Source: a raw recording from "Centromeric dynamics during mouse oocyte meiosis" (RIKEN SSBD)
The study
The collection holds confocal time-lapses of mouse oocytes in meiosis, on SUMO, PIAS ligases, Sgo2 and PP2A at centromeres, and on centromeric cohesion. Sgo2 (shugoshin 2) is known generally as a protector of centromeric cohesin.

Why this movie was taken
It is one raw recording of many, apparently to follow Sgo2 on chromosomes over time; it was not selected for what it shows and may be uneventful. One oocyte expresses Sgo2-SunTag (green) and H2B-mCherry (magenta, chromosomes). Strain, any treatment and the stage at the first frame are not recorded. Left: fluorescence, maximum projection of 10 planes 2.5 µm apart, so depth is lost and overlapping signals merge. Right: transmitted light, middle plane only. Each panel is about 30 µm wide (0.085 µm per pixel), so only part of the oocyte is seen. 141 frames, about 2.1 min apart, 0 to 293.9 min; one is missing and black. Whole-field jumps are probably the microscope re-centring. Images are smoothed, gamma 0.8, with fixed contrast per channel for this movie, so weak signal may be mostly background; bleaching is uncorrected.
Question the movie was meant to answer (inferred): where is the Sgo2 signal relative to the chromosomes, and do its position and brightness, or the chromosome arrangement, change over time?

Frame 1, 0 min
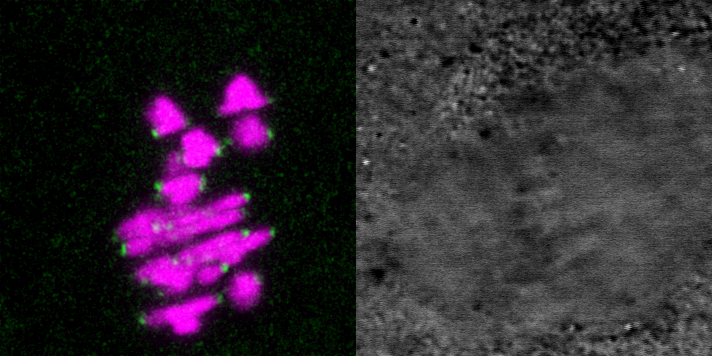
The oocyte is most likely in late prometaphase or metaphase of meiosis I, its homologous chromosomes still joined as bivalents and many already pulled toward opposite spindle poles. Mouse chromosomes are telocentric, so each homolog's centromere sits near one end, and a bioriented bivalent should carry centromeres at its two outer tips. Sgo2 fits this: it forms small foci at the ends of H2B-labelled chromosomes, most clearly as a pair flanking one compact bivalent and at the tips of the long, parallel ones. Metaphase II is less likely, since Sgo2 would then be expected between paired sister chromatids at the plate's middle.

The elongated chromosomes suggest kinetochore tension along one shared axis, and the clear, organelle-poor cytoplasm around them is probably the spindle region. The upper chromosomes look more compact and scattered, perhaps less aligned or seen end-on; overlap in the projection prevents a bivalent count. Paler foci within the mass may be centromeres above or below other chromosomes.

In other work, Sgo2 recruits PP2A, which keeps Rec8 cohesin dephosphorylated and resistant to separase. Arm cohesin is cleaved at anaphase I, while centromeric cohesin holds sisters together until meiosis II. The recording can test whether Sgo2 stays at these centromeres as chromosomes align and, if they do, separate.

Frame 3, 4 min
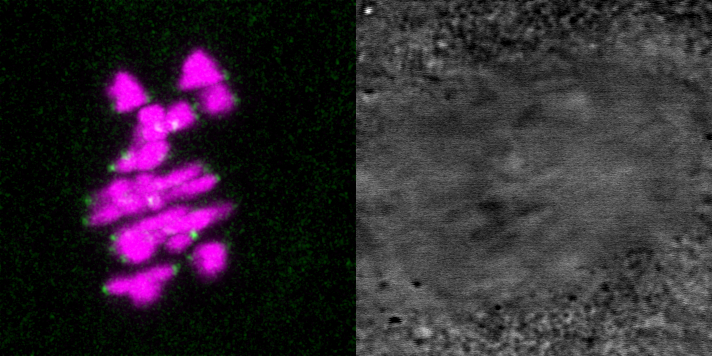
The spindle keeps its bivalents under tension without separating them. The chromosome mass shifts across the field along with the clear zone, so this is whole-spindle or stage movement, not segregation. Within it, the long bivalents stay parallel and similarly stretched, and Sgo2 stays mostly at their outer tips, as expected if homologs remain joined by arm cohesin.

The compact chromosomes just above them rearrange more. One that looked like a single body resolves into two adjoining lobes, with Sgo2 where they meet and at an outer edge. The neighbouring bivalent, earlier flanked by a Sgo2 pair, now extends toward one pole with two foci near that end. Probably kinetochore microtubules are pivoting these chromosomes, or overlapping bivalents have moved apart in projection; the two lobes alone are not evidence that homologs have separated.

Individual Sgo2 foci brighten and fade from one time point to the next, which the coarse plane spacing could cause, so Sgo2 loss cannot be inferred.

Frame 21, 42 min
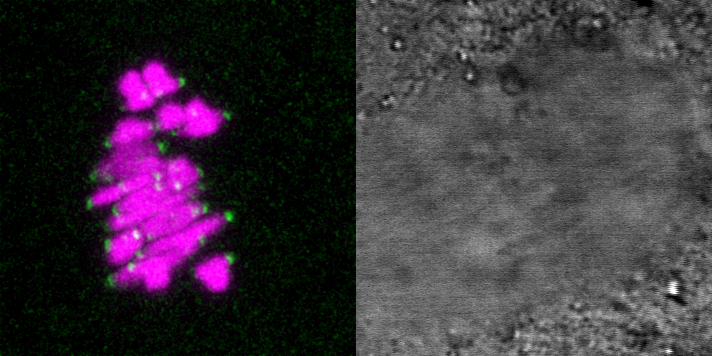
The oocyte stays in prometaphase or metaphase of meiosis I, still repositioning bivalents without separating homologs. The long bivalents remain parallel and stretched along the spindle axis, with Sgo2 at their opposite outer tips, so pole-directed pull is probably still balanced by arm cohesion. Gaps within the array open and close, and the lowest long bivalent now lies against its neighbours, a modest tightening at most.

The compact chromosomes at the upper end are the most mobile. They repeatedly change neighbours: at 36 min three line up with a fourth tucked beneath them, and they then regroup as two adjoining pairs. This reversibility supports reorientation, or tumbling through the projection, over homolog separation. They may be correcting kinetochore attachments, but no microtubules are labelled.

Sgo2 foci still mark chromosome ends, including the pole-facing tip of the isolated lower chromosome. Their flicker shows no sustained decline, so the Sgo2 pool persists at these presumed centromeres through about 40 minutes of chromosome movement.

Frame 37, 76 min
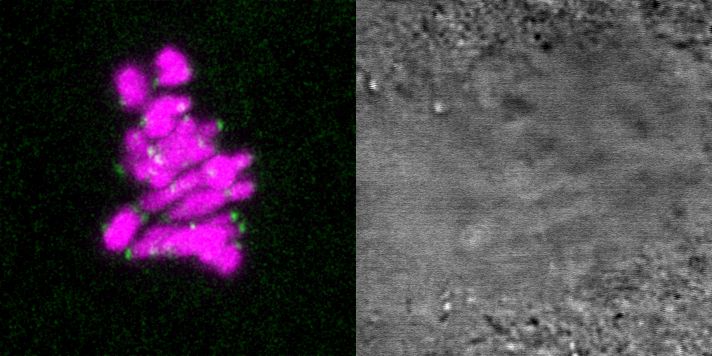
The oocyte first aligned its bivalents more tightly, then loosened that arrangement near the end, and homolog separation is not yet clear. Through 69 min the long bivalents form a compact, roughly parallel stack with Sgo2 at both sets of outer tips, consistent with arm cohesin resisting pole-directed pull. The compact chromosomes at the upper end draw in toward the stack, and the isolated lower one approaches it, backs off slightly, then appears to join or overlap it.

Between 69 and 76 min the order breaks up: gaps open, bivalents splay, two upper chromosomes part, and one body stands apart at the lower pole-facing edge. This could be early anaphase I, but it could also be spindle rotation or renewed reorientation. The detached body has no obvious Sgo2 at its outward tip, where a leading centromere would be expected, so I would not call it a separated homolog.

Many Sgo2 tips look weaker at 76 min, but one time point cannot distinguish loss from focus; several foci remain.

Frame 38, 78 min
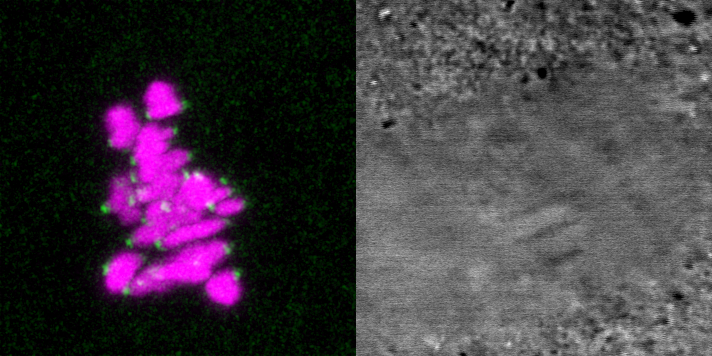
The oocyte still holds its bivalents together, so I would now withdraw the suggestion of early anaphase I at 76 min. The long bivalents remain unbroken and nearly parallel, with Sgo2 at opposite tips. Arm cleavage by separase would be expected to part most homologs almost together, which is not seen.

Sgo2 foci are distinct again at many chromosome ends, so the earlier dimming was not lasting loss. Long chromosomes have also come into view in the transmitted-light middle plane, so a focus shift probably explains much of that change. The detached lower body now carries a clear Sgo2 focus on its outward side, which the earlier note could not find.

A second compact body stands clear on the opposite side of the stack, with Sgo2 near its outer edge. This is most likely the isolated lower chromosome present since the start, which had only overlapped the stack at 73-76 min. The two bodies therefore have separate histories and are unlikely to be the halves of one prematurely separated homolog pair; both are probably bivalents seen obliquely and still reorienting, although the projection cannot prove it. The uppermost chromosome, flanked by two Sgo2 foci, is probably an intact bivalent.

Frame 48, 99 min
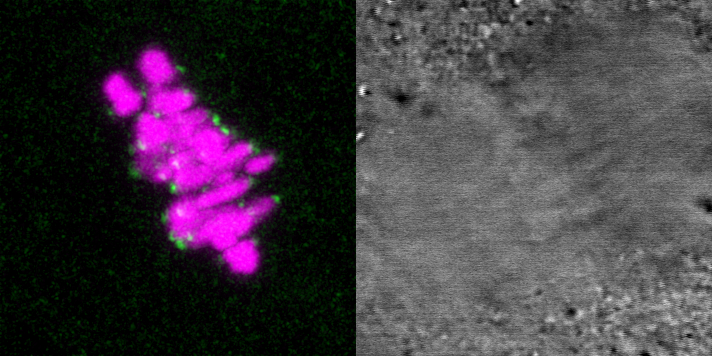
The oocyte is consolidating a metaphase I plate, with no sign of anaphase. By 99 min the bivalents form a narrower band, their long axes crossing it roughly at right angles, and Sgo2 foci concentrate along its two pole-facing edges. That is the arrangement expected when homologous centromeres are pulled to opposite poles while arm cohesin still resists. The band also tilts gradually, probably spindle rotation with some bivalent realignment.

The two detached lower bodies do not travel poleward: one rejoins the stack by about 82–88 min, and the other settles at the plate's lower end. This favours reorienting bivalents over a prematurely separated homolog pair. The two uppermost chromosomes meet around 84 min and part again, so that end remains mobile.

One short body projects from a plate edge, at times seeming continuous with its neighbour. Sgo2 at both ends at 92 min suggests a small, off-centre bivalent, though a stretched homolog remains possible. Sgo2 shows no sustained loss.

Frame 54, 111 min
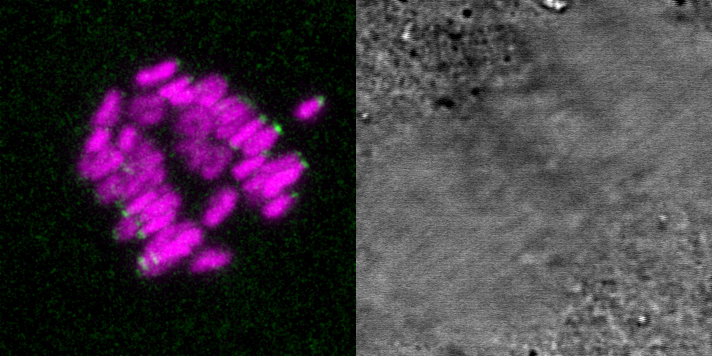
The oocyte enters anaphase I: homologs that had resisted pole-directed pull now part along most of the plate. The bivalents are still largely intact at 107 min, gaps open through the array at 109 min, and by 111 min two sets of shorter rods face each other across a chromosome-poor zone. Such near-synchronous release is expected when APC/C activates separase and arm cohesin is cleaved, though neither is labelled. At the plate's lower end, the compact body opens into two arms at 109 min, and a chromosome remains between the sets at 111 min, perhaps a late-separating homolog.

The short projecting body left the plate first, detaching by 107 min and moving poleward with Sgo2 at its leading tip. I would therefore revise the earlier bivalent reading. At about 2.5 by 1.5 µm it is clearly smaller than the two other isolated rods at 111 min, which are 3.3-4.1 µm long, so it could be a single chromatid or a prematurely released homolog of one of the smallest chromosomes; size alone cannot decide, because mouse chromosomes differ widely in length.

Sgo2 remains on pole-facing tips, consistent with protected centromeric cohesion. Fewer foci are clear at 111 min, but loss cannot yet be separated from focus change.

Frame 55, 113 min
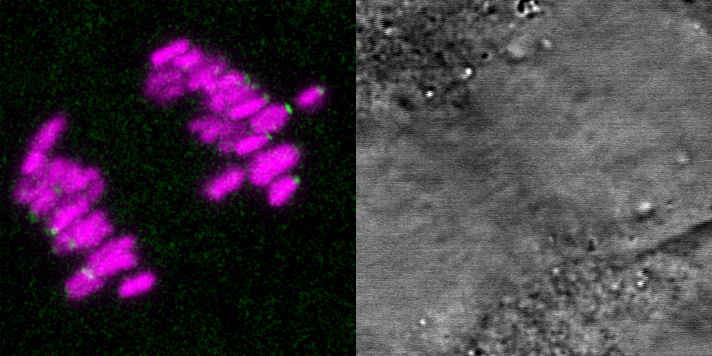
The oocyte completes the visible separation of its homologs: anaphase I goes from partly opened plate to two distinct chromosome sets in about two minutes. The sets move several micrometres farther apart along the same axis, with no H2B-labelled bridge between them. This speed fits arm cohesin being lost almost everywhere at once, with microtubule force, unlabelled here, then unopposed.

The chromosome I suspected of separating late does not stay behind at the midzone; it now trails at the inner edge of one set. The neighbouring rod at the plate's lower end follows the opposite set, so the two were probably homologs parting slightly late. Meanwhile, the set behind the early-released chromosome nearly catches up with it, perhaps because that chromosome is already close to the pole.

Sgo2 persists in a few foci, mostly near pole-facing ends, supporting centromere-led movement and retained protection. Many chromosomes lack a clear focus, but it is too early to call this loss.

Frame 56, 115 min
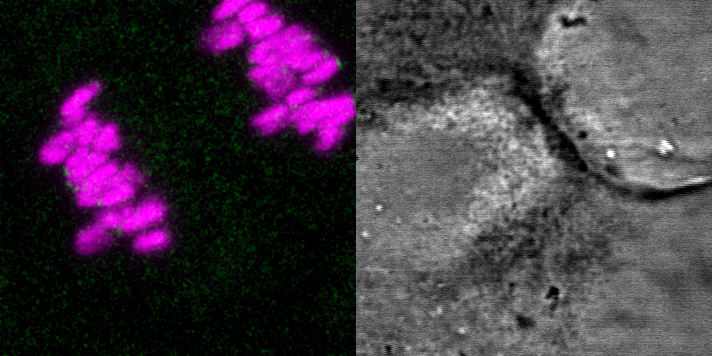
The oocyte continues anaphase I and may be starting to divide its cytoplasm. Relative to each other, the two homolog sets have moved roughly another 2–3 µm apart, although much of their shift across the field is shared. The chromosomes remain condensed rods, with no H2B-labelled bridge, and the lagging rod keeps its place at the inner edge of its set. The early-released chromosome can no longer be followed, probably because it has left the field.

In transmitted light, a dark, curved boundary now passes between the sets, continuous with the cell edge, and granular cytoplasm occupies part of the formerly clear midzone. This could be a furrow beginning to form the first polar body, but so abrupt a change could also reflect a different focal plane.

Sgo2 is weaker on both homolog sets at once: only a few pole-facing tips still carry a focus, and the brightest foci have lost roughly a third of their contrast since 113 min. The H2B-labelled rods are as sharp and bright as before, so defocus is an unlikely explanation. Sgo2 is probably leaving the centromeres, or being degraded there, as anaphase proceeds; the movie cannot tell which.

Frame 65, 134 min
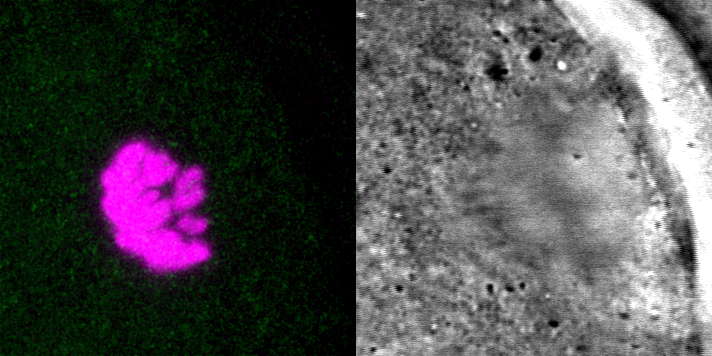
The oocyte moves from anaphase I into a telophase-like state and appears to pinch off the first polar body. The homolog sets keep separating until about 124 min, their upper ends going from about 15 µm apart at 115 min to nearly 22 µm, and then come some 4 µm closer by 130–132 min. The boundary between them persists and deepens while the organelle-poor midzone shrinks to a small oval at a neck, then disappears, so I now favour a real furrow over the earlier focus explanation. One set leaves the field, presumably inside the polar body.

From about 126 min the retained chromosomes draw together, and by 134 min they form a dense cup in clear cytoplasm beneath the cortex, its open side facing the departed set. Centromeres gathered near the pole with arms trailing would produce this shape. The other set also curves by 130 min.

One clear pole-facing Sgo2 focus remains at 118 min, and none stands above background from about 122 min. The rods are then still separate and sharply labelled, so this is loss from centromeres rather than crowding or defocus. In mouse spermatocytes, too, SGO2 leaves centromeres after anaphase I, by early interkinesis (PMC2652116). Diffuse Sgo2 in the cytoplasm becomes brighter, which fits dispersal but could partly reflect depth; whether centromeric cohesion remains is not visible.

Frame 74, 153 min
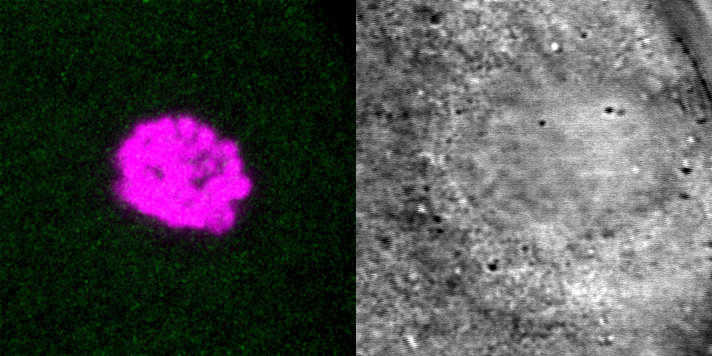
The oocyte keeps its retained chromosomes packed together after anaphase I and is probably in transition to meiosis II. The open cup closes between 134 and 147 min, and by 151-153 min it is a rounded mass about 10 µm across, with only small gaps inside. Its projected area grows by about a tenth rather than shrinking, so I favour a ring or cup turning to face us, with arms folding inward, over simple compaction.

The knobbly outline and rod-like lobes indicate that chromosomes remain individually condensed, and no nuclear boundary appears. In other work, mouse oocytes pass straight from meiosis I to meiosis II without an interphase (PMC4418673). An organelle-poor zone persists beside the mass toward the cortex, possibly where a new spindle is assembling, but microtubules are unlabelled and no plate has formed.

Sgo2 shows only diffuse cytoplasmic signal, about twice as bright as at 115 min, with no foci above background on the chromosomes. Overlying H2B does not explain this, because Sgo2 is read in its own channel and foci lying over H2B were easily seen in the metaphase I plate. The centromeres therefore appear to be largely without detectable Sgo2 at this stage.

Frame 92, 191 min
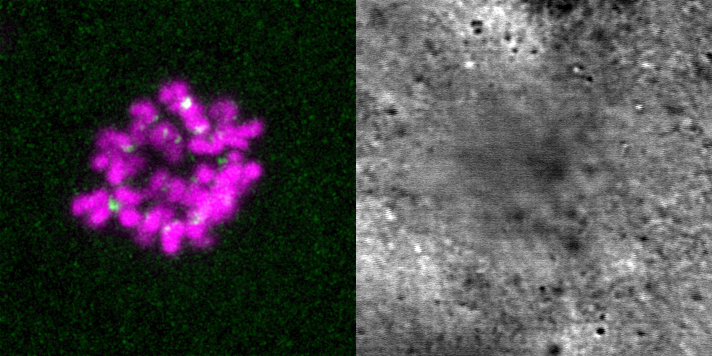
The oocyte appears to enter prometaphase II: after a pause, its packed chromosomes individualise and Sgo2 returns to presumed centromeres. The mass stays tight until about 172 min, loosens by 178 min, and by 191 min is an open ring roughly 15 µm across. H2B-labelled chromosomes stay condensed throughout, which supports direct passage to meiosis II without a nucleus re-forming. The spreading is probably driven by microtubules of a new spindle and chromosome arms pushed outward, with the ring perhaps surrounding that spindle, but none of this is labelled.

One or two faint Sgo2 foci at 178 min are followed by several at 183–185 min and about twenty brighter ones by 191 min. Some lie where two or more H2B lobes meet, as expected for sister chromatids still joined at the centromere, although the projection could juxtapose neighbours. Their contrast more than doubles in this interval while the diffuse cytoplasmic signal stays level, so Sgo2 is re-accumulating rather than being unmasked. In mouse spermatocytes SGO2 likewise reloads onto centromeres between the divisions (PMC2652116). Whether it protects cohesin here is not tested.

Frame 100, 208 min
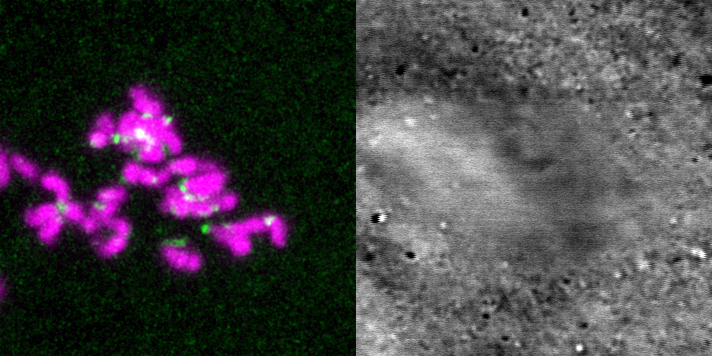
The oocyte appears to be progressing through prometaphase II, its chromosomes first spreading as a ring and then rearranging into irregular clusters. From 191 to 202 min the ring widens and individual lobes separate, with Sgo2 foci lying on average about 1 µm closer to its centre than the H2B-labelled chromatin by 202 min. This is the layout expected if centromeres attach to a spindle inside the ring while arms point outward. Between 202 and 206 min the ring breaks up, and by 208 min its chromosomes spread over about 20 µm without forming a plate. A bipolarising or rotating spindle would do this, but microtubules are unlabelled. Transmitted light does not outline one: a pale zone with a curved edge slides in from the side and comes to overlie some of the chromosomes, so another cell surface may be pressing against the oocyte here.

Sgo2 becomes more conspicuous, its foci rising from about 20 to more than 35, and now forms short bands where lobes meet or just beyond the H2B signal. This continues the re-accumulation. The bands may be sister centromeres under tension, still joined; no coordinated sister separation is visible.

Extra H2B bodies enter at the field edge, on the side the pale zone came from, by 206 min. They could be displaced chromosomes, but polar-body chromatin is more likely.

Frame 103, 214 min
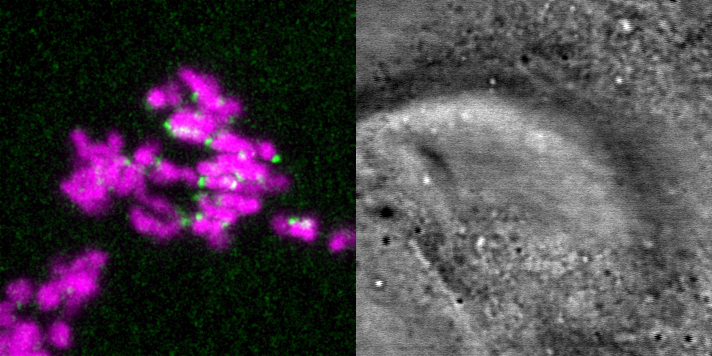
The oocyte is gathering part of its chromosome set toward a possible metaphase II plate, but congression is incomplete. From 208 to 214 min, most of the scattered clusters merge into an oblique band of rods lying largely parallel. One small chromosome detaches by 210 min and stays apart, so its attachment may still be unstable. Kinetochore capture by a bipolarising spindle would explain this sorting, but microtubules are unlabelled.

The dimmer group beside the band probably has two origins. Some of it is oocyte chromosomes with Sgo2 foci, and some is H2B-labelled material that entered from the field edge after 206 min and merged with them in projection. A separate mass near that edge lies beyond an apparent cell boundary and is probably first-polar-body chromatin. The curved, bright-rimmed body with granular contents that now fills much of the transmitted-light plane is more likely the polar body pressed over the oocyte than the outline of a spindle, since oocyte chromosomes lie across its rim.

Sgo2 remains in foci and short bands within the band and along its edges, including tips pointing into the gap between the groups. Paired foci could be sister centromeres under tension; no coordinated separation is visible. The probable polar-body mass has only a few weak foci although its H2B is nearly as bright as the oocyte's, which hints that re-accumulation is poorer there.

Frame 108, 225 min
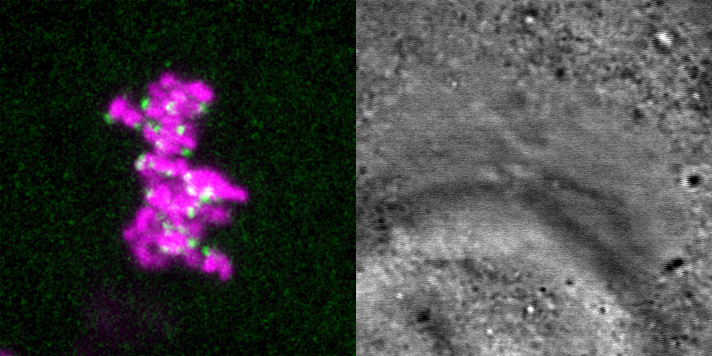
The oocyte is assembling a metaphase II plate: its chromosomes close into a single column about 17 µm long, with sister centromeres probably drawn toward the spindle equator. Gaps remain at 216-218 min, then close quickly, and by 223 min Sgo2 foci are scattered through the plate while H2B-labelled arms splay to both sides. This contrasts with meiosis I, when foci formed two rows at the pole-facing edges. It is the layout expected as sisters biorient, though the foci are not yet confined to the middle.

The detached small chromosome opens into a V by 218-220 min, with Sgo2 near its apex, then reaches the plate's lower end by 225 min. This suggests sisters joined at the centromere with their arms apart, although Sgo2's presence does not show it is protecting cohesin. Another chromosome at the opposite end remains off-line, so congression is unfinished.

Not all of the side group joined. One large body with little Sgo2 fades together with the polar-body mass as the rounded, granular body in transmitted light slides away from the plate, which supports its being polar-body chromatin overlapping in projection. As that body moves off, the plate is left in smooth, organelle-poor cytoplasm that could be the new spindle.

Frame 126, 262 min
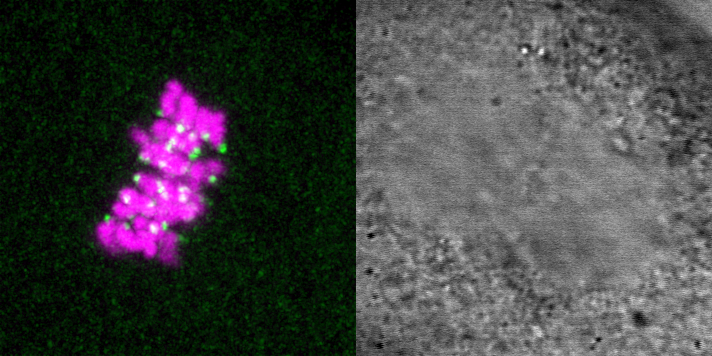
The oocyte consolidates its metaphase II plate, with no coordinated sister separation. The main event is one chromosome's excursion. It projects poleward from 235–237 min, and by 244 min its tip is nearly 7 µm from the plate, with Sgo2 near its outward end and an arm trailing back. At 246 min a thin, beaded H2B strand links it to the plate, with Sgo2 partway along; the strand is shorter at 248 min and has withdrawn by 250 min, leaving a bulge at that level. So the chromosome was drawn back rather than lost to focus. A chromosome pulled mainly by one pole, then reoriented, would behave this way.

By 256-262 min the plate is a more even, oblique band. It lies roughly across the long axis of a large oval organelle-poor zone, as expected for a bipolar spindle, though microtubules are unlabelled.

Sgo2 shows no sustained decline. Its foci, some paired, are scattered through the plate and reach both edges, still unlike the two edge rows of meiosis I. Pairs may be tensed sister centromeres; edge foci could mark off-centre chromosomes. Neither tells us whether cohesin is protected.

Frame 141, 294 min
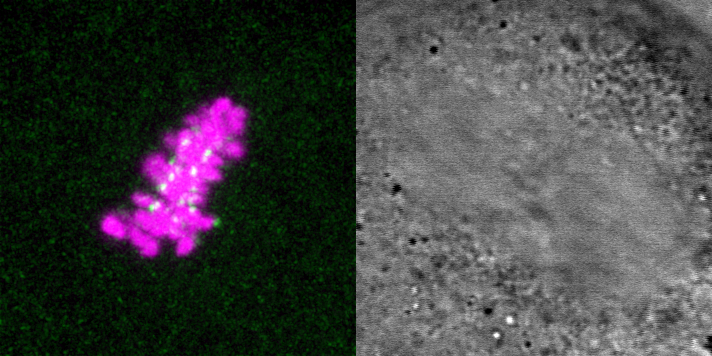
The oocyte holds its metaphase II plate to the end of the recording, with no coordinated sister separation. A cleft at the plate's upper end at 277 min closes by 283 min, so it was local movement, not anaphase. The lower end keeps a foot of chromosomes projecting toward one pole, so alignment there remains incomplete. In other work, unfertilised oocytes arrest here because Emi2 inhibits APC/C (PMC11811201); that would explain the stability, but neither is labelled.

By 294 min the upper plate is narrower, through tighter alignment or rotation to a more edge-on view. In this last view Sgo2 foci lie mainly in two inner rows about 2 µm apart, with H2B-labelled arms splaying outward, as expected for bioriented sister centromeres under tension. In the preceding frames the foci are spread more evenly across the plate, so the two rows may owe much to a favourable viewing angle. Live imaging elsewhere places Sgo2 between the sister kinetochores of arrested metaphase II oocytes (PMC8013787). One focus remains at an outer edge near the lower end. Sgo2 persists, but separase-resistant cohesin remains untested.

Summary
The oocyte appears to complete meiosis I and reach metaphase II. From 0 to 107 min it holds homologs together as bivalents, with Sgo2 at their outer, presumably centromeric tips. The bivalents reorient repeatedly and form a tighter plate by 99 min. At 109–113 min most homologs separate within a few minutes, as expected when separase cleaves arm cohesin while centromeric cohesin still joins sisters; neither is labelled. The sets move apart until about 124 min, and a furrow appears to pinch off the first polar body by about 134 min. Sgo2 foci fade over the same minutes and are gone by about 122 min.

The retained chromosomes stay condensed and pack into a rounded mass by 151–153 min, with no visible nucleus re-forming. They loosen from 178 min, open into a ring by 191 min, scatter at 208 min and form a plate by 223–225 min, probably driven by an unlabelled spindle. Sgo2 foci reappear from 178–191 min and persist near presumed sister centromeres. One chromosome strays almost 7 µm toward a pole at 244 min and is drawn back by 250 min. The plate holds to 294 min without coordinated sister separation.

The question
The movie answers this largely. Chromosome arrangement clearly changes: bivalents (0, 78 min), separating sets (111–115 min), a packed mass (153 min), a ring (191 min) and a second plate (225–294 min). Sgo2 position also changes, from two rows of pole-facing chromosome tips in meiosis I (0, 78, 99 min) to foci scattered through the plate in meiosis II (225, 262 min), with two inner rows clear only at 294 min.

Sgo2 brightness changes too. Foci dim on both homolog sets at 113–118 min while H2B rods stay sharp, are absent at 122–172 min, and are back to metaphase I contrast by about 200 min. H2B does not hide them, since foci over H2B are readily detected before and after. Contrast is only relative, because bleaching and depth are uncorrected. Centromere identity is inferred, and cohesin protection is untested.

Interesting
1. Sgo2 leaves centromeres during anaphase I and reloads before metaphase II, about an hour later. I am confident of both in this movie. Two sister recordings that begin near anaphase I (L17, L24) show the same loss and return, and mouse spermatocytes lose and reload SGO2 between divisions (PMC2652116). It raises the question of what keeps sisters together in the gap. Photoconverting Sgo2 at 150 min would show whether the old pool returns, and blocking reloading would test its need.

2. A short chromosome body leaves the meiosis I plate by 107 min, just before general separation, with Sgo2 at its leading tip. At about 2.5 µm it is shorter than the other isolated rods, so it could be a single chromatid or a small, prematurely released homolog, and so a possible route to aneuploidy. Confidence is low, because projection hides its partner. Tracking kinetochores in three dimensions and counting chromosomes afterwards would test it.

3. The probable polar-body chromatin has only a few weak Sgo2 foci at 214 min, while the oocyte's chromosomes have many. Its H2B is nearly as bright, and probable polar-body chromatin in sister recordings also has fewer or no clear foci (L12, L24), so focus alone is unlikely to explain it. Recruitment, which in oocytes needs Mps1 and Bub1 kinase activities (PMC5612927), or Sgo2 supply may differ between the two compartments. Confidence is moderate. Imaging both compartments fully, with Sgo2 and phosphorylated H2A staining, would test this.

